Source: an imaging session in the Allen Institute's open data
# A small group of cells near the surface of visual cortex reacts for seconds to a wrong grating

A mouse watched the same four gratings go round for 28 minutes, and now and then one was wrong. Among nearly two thousand neurons in its visual cortex, average activity was soon back to normal. A group of 42 cells, most of them within about 60 µm of the brain's surface, did something else. Ordinary gratings held them down. A wrong grating briefly doubled their estimated firing, and they stayed raised through the whole of the next, normal sequence. Eleven other cells did the reverse. A missing grating left no such trace in the group, although the pattern of activity across the wider population still revealed either change.

The two groups behave like two classes of inhibitory neuron known to oppose each other. Here they were found by their activity alone, in a mouse whose excitatory and inhibitory cells carried the same label. Their identity is therefore a guess, while their behaviour is measured.

## The system and the experiment

Primary visual cortex (V1) and the neighbouring lateromedial area (LM) are the first two cortical stages of mouse vision. Most of their neurons are excitatory and prefer particular orientations and directions of motion. Layer 1, at the surface, holds the dendrites of those cells, long-range axons carrying context from other areas, and a sparse population of inhibitory neurons.

Other work describes a contest among the inhibitory cells. Somatostatin (SST) cells are driven by large, strong stimuli. Cells expressing vasoactive intestinal peptide (VIP) are suppressed by high contrast, and the two classes inhibit each other (Millman et al., 2020, eLife). In auditory cortex, SST cells also control the sensory responses of layer 1 cells marked by the gene NDNF (Abs et al., 2018, Neuron).

This session followed 983 neurons in V1 and 960 in LM of a four-month-old male mouse for 74 minutes. Each area was imaged about 9.5 times a second at four depths, near 55, 160, 310 and 415 µm. The calcium indicator, jGCaMP8s, was targeted to cell bodies. Activity is given as the percentage rise of fluorescence above baseline (ΔF/F), and differences as percentage points. Values after ± are standard errors.

The mouse had no task and ran on a disc for 58% of the time. The main block repeated full-screen drifting gratings at 90°, 45°, 0° and 45°, then grey, each for 0.27 s. In 140 of the 1,248 cycles the third item was replaced, 35 times each, by a 90° grating, a 45° grating, grey, or a uniform field without stripes, possibly seen as a flash. Other blocks showed gratings in random order, one grating continuously or at irregular intervals, small patches of grating, and a film played twice in a row.

The basic visual responses were normal. Stimulus-specific activity began within about 0.1 s of onset, and 90% of cells responded differently to different directions of motion.

## 1. A tightly coupled group occupies the top of cortex

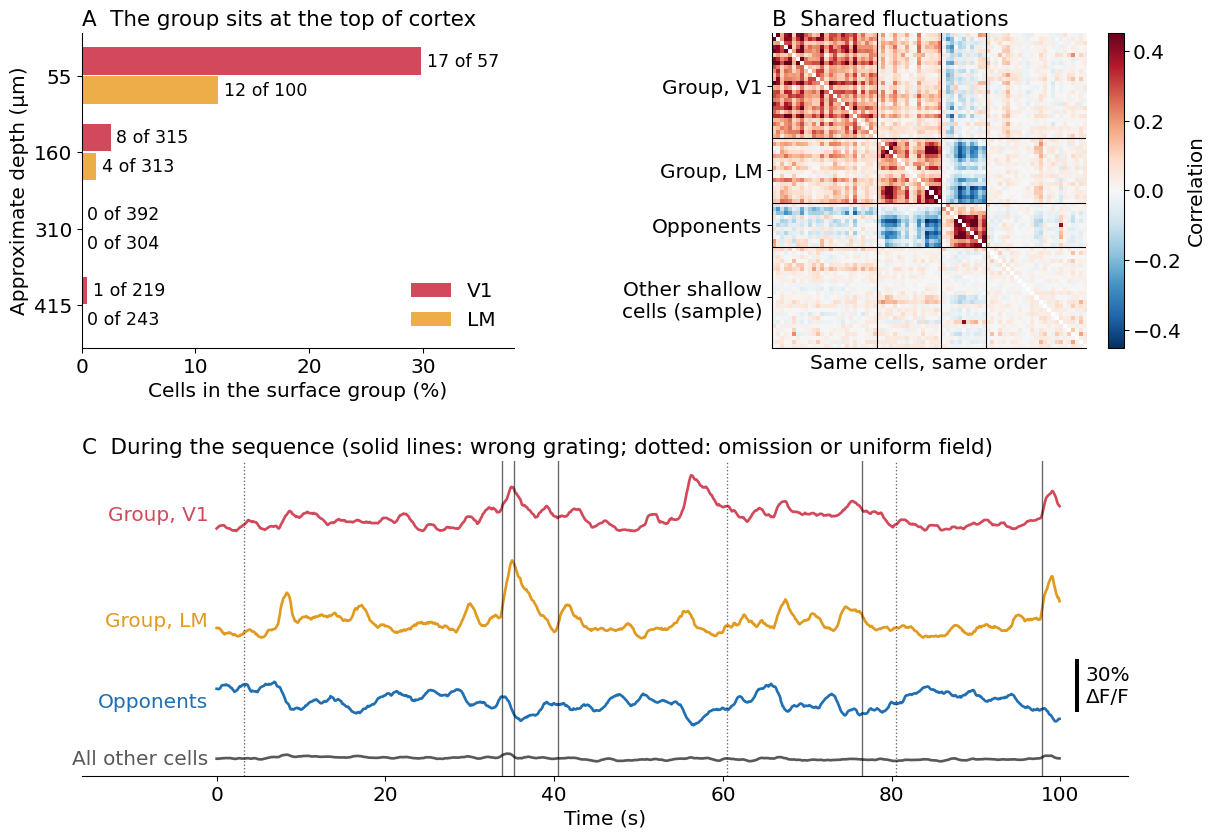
The 42 cells, called the surface group here, stood out because they rose and fell together outside the sequence block. They made up 30% of the shallowest cells in V1 and 12% in LM, but only 2% of cells near 160 µm. Just one of the 1,158 deeper cells belonged (panel A), though a looser criterion adds dozens of more weakly coupled cells, many of them deep. The 12 members near 160 µm were small, with a median cross-section of 100 µm² against 154 µm² for their neighbours.

Their coupling held in the sequence block, which was not used to set membership. With the effects of stimulus, running and pupil size removed, two members in the same area had a mean correlation of 0.21. Other pairs averaged 0.014, and other shallow cells about 0.02 (panel B). Distance mattered little: the correlation was 0.23 for members within 100 µm of each other sideways and 0.19 beyond 300 µm. It was 0.20 between depths, and 0.20 after discounting the glow of surrounding tissue, so stray light is an unlikely cause.

Pairs with one member in V1 and one in LM correlated at only 0.08. Each area may thus have its own version of the group, though these pairs also lay farther apart. The probable mechanism is a common input that pools activity over hundreds of micrometres. Electrical junctions between the cells could add to it, but the recording cannot show them.

## 2. Eleven cells move in the opposite direction

Eleven cells, eight of them in LM, tended to fall when the surface group rose. These opponents were also picked outside the sequence block and kept their behaviour within it. Of the pairs formed by an opponent and a group member in the same area, 90% were negatively correlated, with a mean of −0.15. In LM the averages of the two sets correlated at −0.53, and the opponents there were tightly coupled to one another, at 0.36. The see-saw is visible in the traces (panel C), and it was equally strong in uncorrected fluorescence.

The two sets had opposite tastes in the blocks used to pick them. Every opponent was more active for at least 12 of the 14 grating directions than for a blank screen. The median member of the surface group preferred the blank to all 14.

Broad responses to large gratings are what SST cells are known for. Shallow position and suppression by contrast suggest VIP or NDNF cells. Inhibition between the two sets would explain the see-saw, although a third input that drives them in opposite directions would do so too. One detail fits poorly. Four opponents lay in the shallowest LM plane, above where SST cell bodies are expected, though that plane may graze layer 2.

## 3. A wrong grating tips the balance for two seconds or more

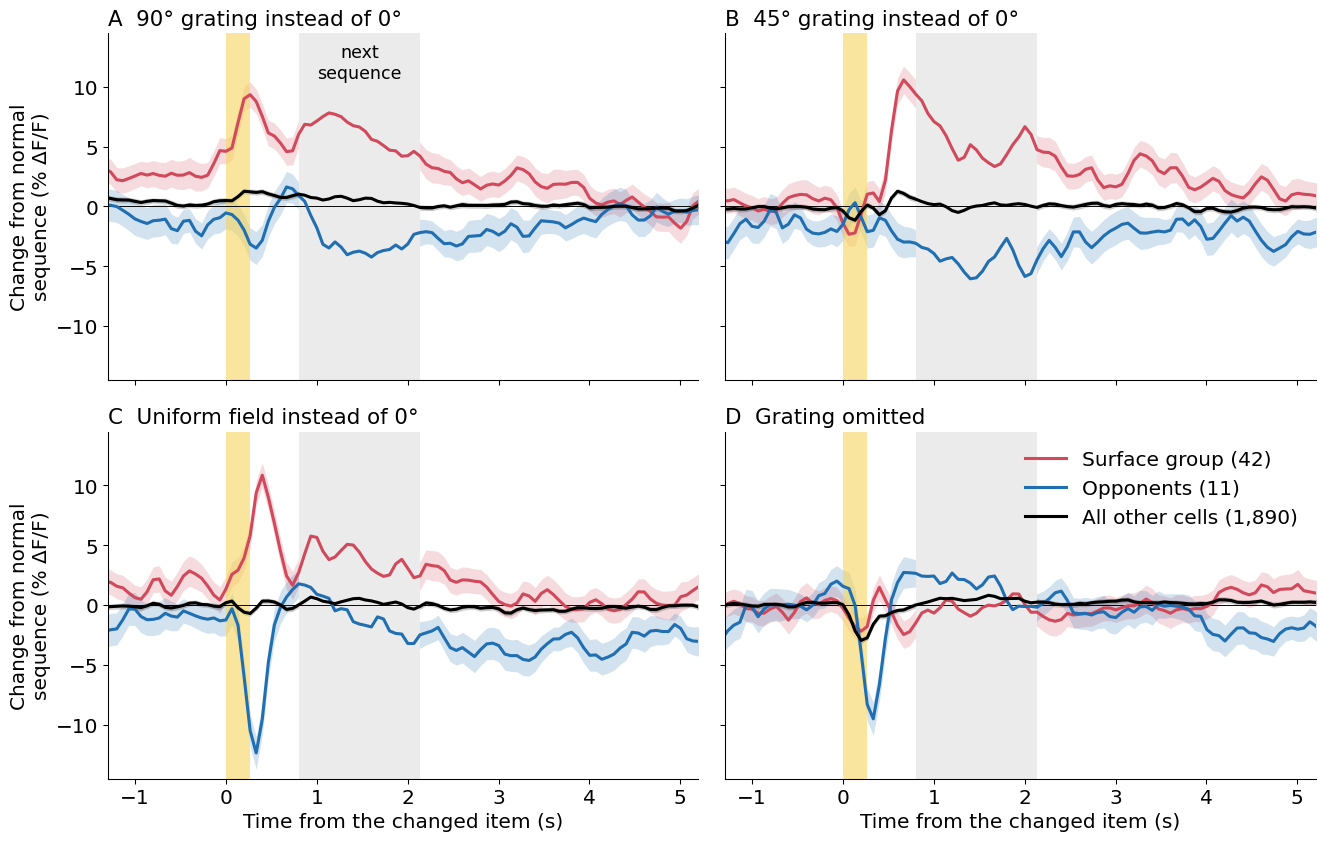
The next sequence started 0.8 s after a wrong grating began (yellow marks the changed item, grey the next sequence), and it usually contained nothing odd. Yet during it the surface group stood 5.0 ± 0.6 points above its usual level of 4.4%, allowing for behaviour and for its activity just beforehand. None of about 300 time-shifted comparisons gave so large an effect. The opponents fell by 2.9 ± 0.7 points, while the average of all other cells moved by 0.3.

The rise was significant in 31 of the 42 members, against 7% of other cells, or about 130. It appeared in both areas. It had roughly halved one cycle later and was no longer reliable after about 3.5 s. The uniform field produced a sharp peak of about 10 points (panel C) and a smaller lasting rise, of 3.5 points.

The mouse gave no outward sign of noticing. After wrong gratings its speed changed by 0.2 ± 1.2 cm/s and its pupil diameter by 0.3 ± 0.5%, and rapid eye movements were no more frequent. The group's response occurred in both running and stillness, about twice as strongly in running, and it did not weaken over the 28 minutes.

Lingering calcium explains only part of it. Estimated firing, which discounts the slow decay of the signal, nearly doubled in the first 0.8 s and was still up by about a third during the next sequence. A much larger rise, produced by a long grey screen, vanished within a second once a grating came on.

The two wrong gratings seem to work differently. The 90° grating raised the group by 5.8 ± 0.7 points within a third of a second (panel A). This figure allows for the fact that the group was already somewhat high before these trials, presumably by chance. When gratings came in random order, 90° and 0° differed by only 0.2 ± 1.2 points. This response therefore depends on what came before.

The 45° substitution simply made one direction last for three items, and the group did not rise until about half a second had passed (panel B). Chance repeats in the random block also raised the group. Added up, they predict a lasting rise of 4.2 ± 1.6 points, against 5.1 observed. This rise may need no learned expectation, but the estimate is loose, and repeats predict only about half of the early peak.

Each wrong grating repeats a direction seen within about the last half second, so repetition and error cannot be separated here. In a later block, a continuously shown grating briefly switched to a different direction 16 times, and this left no lasting rise (−0.1 ± 1.6 points). That hints at repetition, although the uniform field worked without it.

The opponents do not seem simply to tire and release the group. After the 45° grating the group peaked at 0.7 s, and the opponents reached their low only at 1.4 s. A better guess is that another input drives the group, which then suppresses the opponents, and that mutual inhibition holds the new balance.

Whatever its source, the signal is noisy. On single trials, the group's mean ranked a cycle with a wrong grating above a normal cycle only 67% of the time, and the pattern across its members 78%. The pattern across the far more numerous other cells, read during the same next sequence, did so 96% of the time (92% in estimated firing). Lingering calcium and adaptation in tuned cells probably supply much of that record.

## 4. A missing grating barely moves the group, and tuned cells follow the screen

When grey replaced the third grating, the opponents dipped sharply, but the surface group did not take over (panel D). Its activity in the next sequence changed by −0.4 ± 0.9 points, while the pattern across other cells still revealed the omission 93% of the time. So the group does not mark every broken rule, and the mere absence of the 0° grating does not cause its response. Grey already occurred once in every cycle, which may have made an extra grey unremarkable. Among random gratings, an equally brief but rarer blank raised the group at once, by about 5 points.

Cells tuned to the gratings showed little sign of expectation. During running, the 99 cells that preferred 0° reached 18.6% when their grating appeared and 0.5% when it was omitted. They did not fill in the missing item. About 2.5% of all cells had more fluorescence for the unexpected grey than for the scheduled one, and fewer still had more estimated firing.

The 133 cells that preferred 90° gave 11% more fluorescence to the wrong 90° grating than to the same grating in random order. In estimated firing the difference was 2%, which was not significant. Nor did the tuned cells tire of the sequence. Their response during running averaged 18.5% in the first minutes of the block and 19.2% in the last.

In mice running through a familiar virtual environment, VIP cells help to amplify the responses of cells tuned to an unexpected stimulus (Furutachi et al., 2024, Nature). This session offers little support for such amplification. Tuned responses were about 6% larger in the sequence after a wrong grating, but they grew about as much after an omission, when the surface group stayed quiet. The tuned cells here are probably governed mainly by their visual input.

## 5. This cortex is more active on a grey screen than during a repeated grating

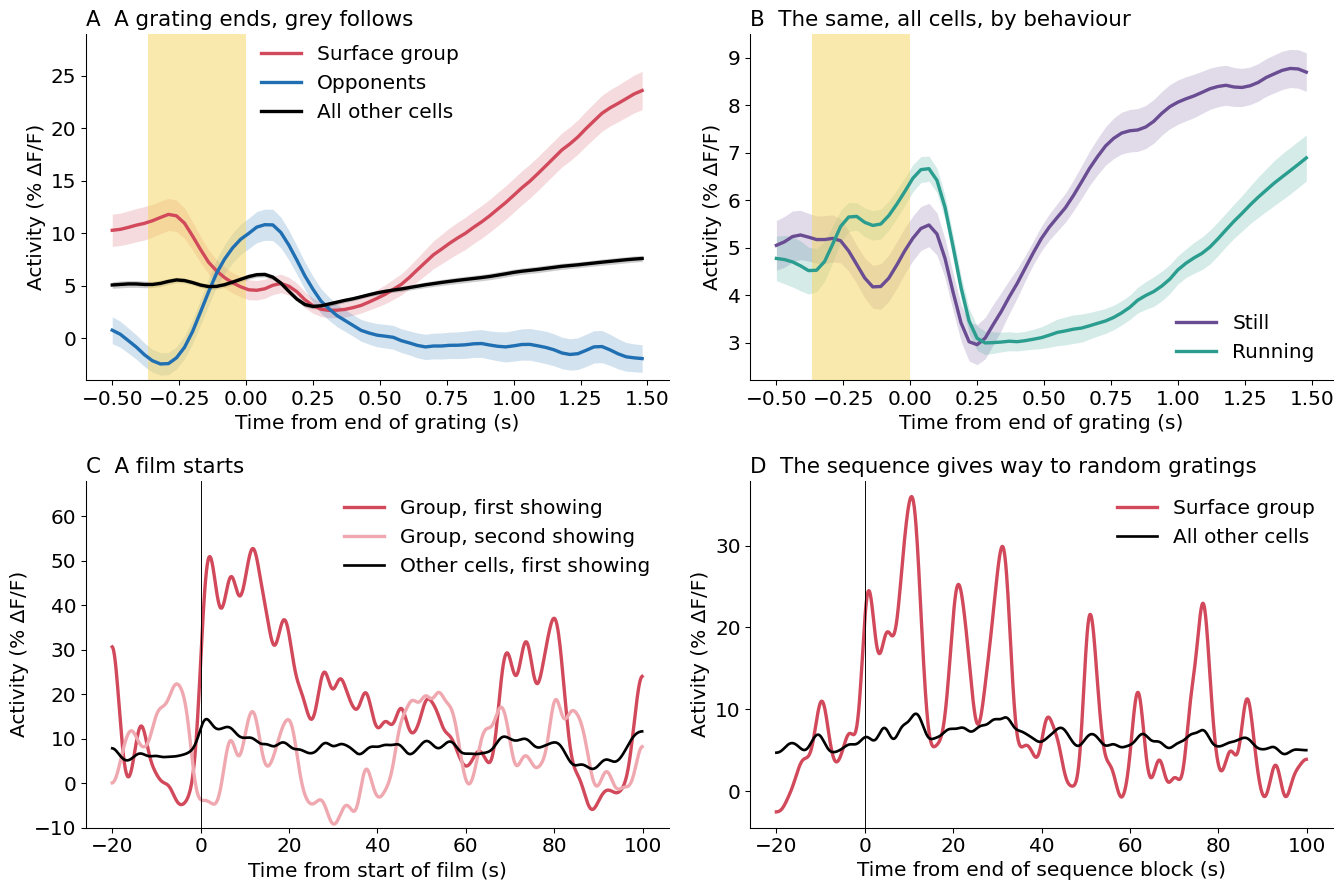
In the block that showed a single grating at irregular intervals, mean activity was 5.5% during the grating. It fell to 3.2% a quarter of a second after the grating ended, then climbed to 7.4% after more than a second of grey. At that point 28% of cells were significantly more active than during the grating, and 19% were less active. Cells that preferred grey were found at every depth. The comparison involves only one direction, which many cells did not favour.

The surface group was an extreme case (panel A). It stayed low for about half a second and then ramped, from 6% during the grating to 20% late in the gap. The opponents did the reverse.

VIP cells are known to ramp between familiar images and during omissions (Garrett et al., 2020, eLife). Here the ramp appeared although the gaps varied unpredictably. Slow release from the inhibition set up by the grating would be enough to explain it.

Running prolonged the quiet spell (panel B). The population recovered halfway in about 0.6 s when the mouse was still and about 1.0 s when it ran. Stronger inhibition during running is a possible cause. Among the cells that clearly preferred grey, however, the delay was only about 0.1 s, and in a block with mixed directions running did not lower their recovery.

## 6. Some changes of scene drive the group for half a minute

The group rose far more when the film first began (panel C). It averaged 44% over the first 20 s, against 6% when the film looped back to the same 20 s five minutes later. All 42 cells were more active the first time. Other cells differed much less, at 11% against 7%. The excess was gone after about 40 s. Running speed was the same on both occasions, but the pupil was 16% wider the first time, so arousal or a change in screen brightness may have contributed.

The end of the sequence block had a similar effect (panel D). When random gratings separated by grey took over, the group went from 4.5% to 19%. It was back at 7% in the second minute, although the same kind of stimulus continued and the mouse kept running.

This resembles the response of VIP cells to novel images in the study by Garrett and colleagues. But the group rose clearly at only three of the seven changes of block, and it did not rise when the sequence itself began. These are single events, from periods that helped define the group. They could reflect adaptation as easily as recognition of something new.

## 7. Running changes which cells are active, with little warning

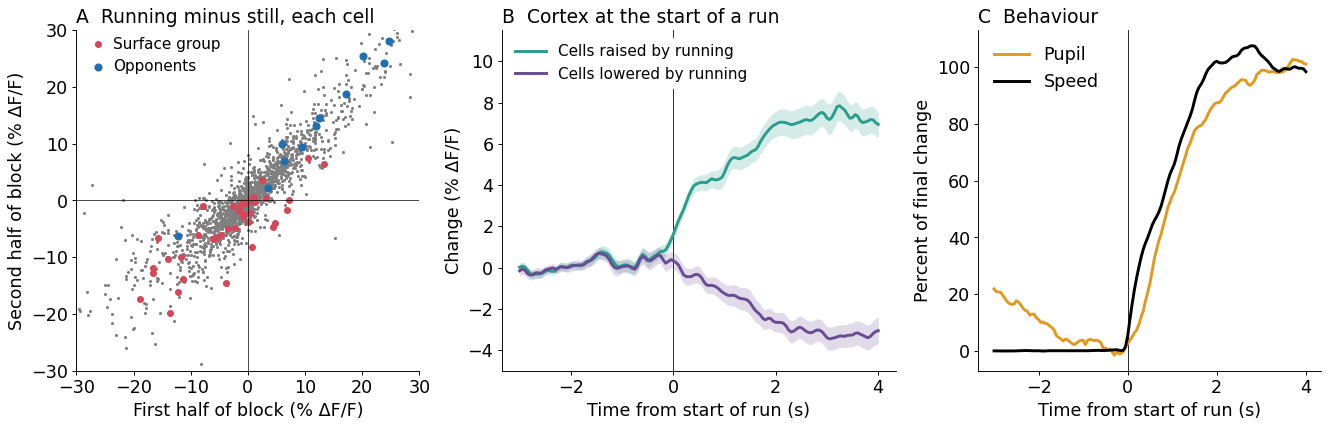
During the sequence, mean activity was nearly the same in running and stillness, at 5.2% and 4.8%. Underneath, 38% of cells were significantly more active in running and 40% less. Each cell's preference was stable, correlating at 0.92 between the two halves of the block (panel A). Tuned cells answered their preferred gratings about 57% more strongly in running.

Running also tilted the see-saw, in a direction that depended on the screen. During the sequence the opponents rose by 12 points, while the surface group fell from 8.9% to 3.5%, mainly through its shallowest members. But running raised the group by about 7 points during small patches of grating and by 15 during the film, when the opponents gained 3 points or less. This fits the finding that running strengthens SST responses to large stimuli and VIP responses to small ones (Dipoppa et al., 2018, Neuron). During the sequence, the opponents may simply win.

Visual cortex barely anticipated the decision to run. Across 59 starts, at most a handful of cells changed significantly in the half second before the disc moved. The cells raised by running had made about a fifth of their eventual rise when it did. They reached half of it 0.35 s after the start, ahead of running speed at 0.75 s and the pupil at 0.9 s (panels B and C). The cells lowered by running took over a second. This order suggests a fast excitatory signal arriving with the movement, followed by slower suppression, though calcium decay exaggerates the difference.

The pupil widened by about 20% after a start, and rapid eye movements rose from about 4 a minute at rest to 12 in running. The stimulus also reached the legs. Running speed, averaging 33 cm/s, swung by 1.8 cm/s with each cycle of the sequence and peaked during the last grating.

## What this session adds

In this one mouse, a wrong grating left a shared, lasting rise in about 2% of the recorded cells, concentrated at the cortical surface and mirrored by an even smaller set. An average over all cells would nearly have missed it. Yet the wider population held the more reliable record of what had been shown, and the group is no general error detector. It ignored omissions from the sequence but responded to prolonged grey, to some changes of scene and, depending on the screen, to running.

Two tests would settle much of this. Labelling the cells would show whether the two sets are the inhibitory classes they resemble. A wrong grating in a direction absent from the sequence would show whether the surface group responds to error itself or to repetition.

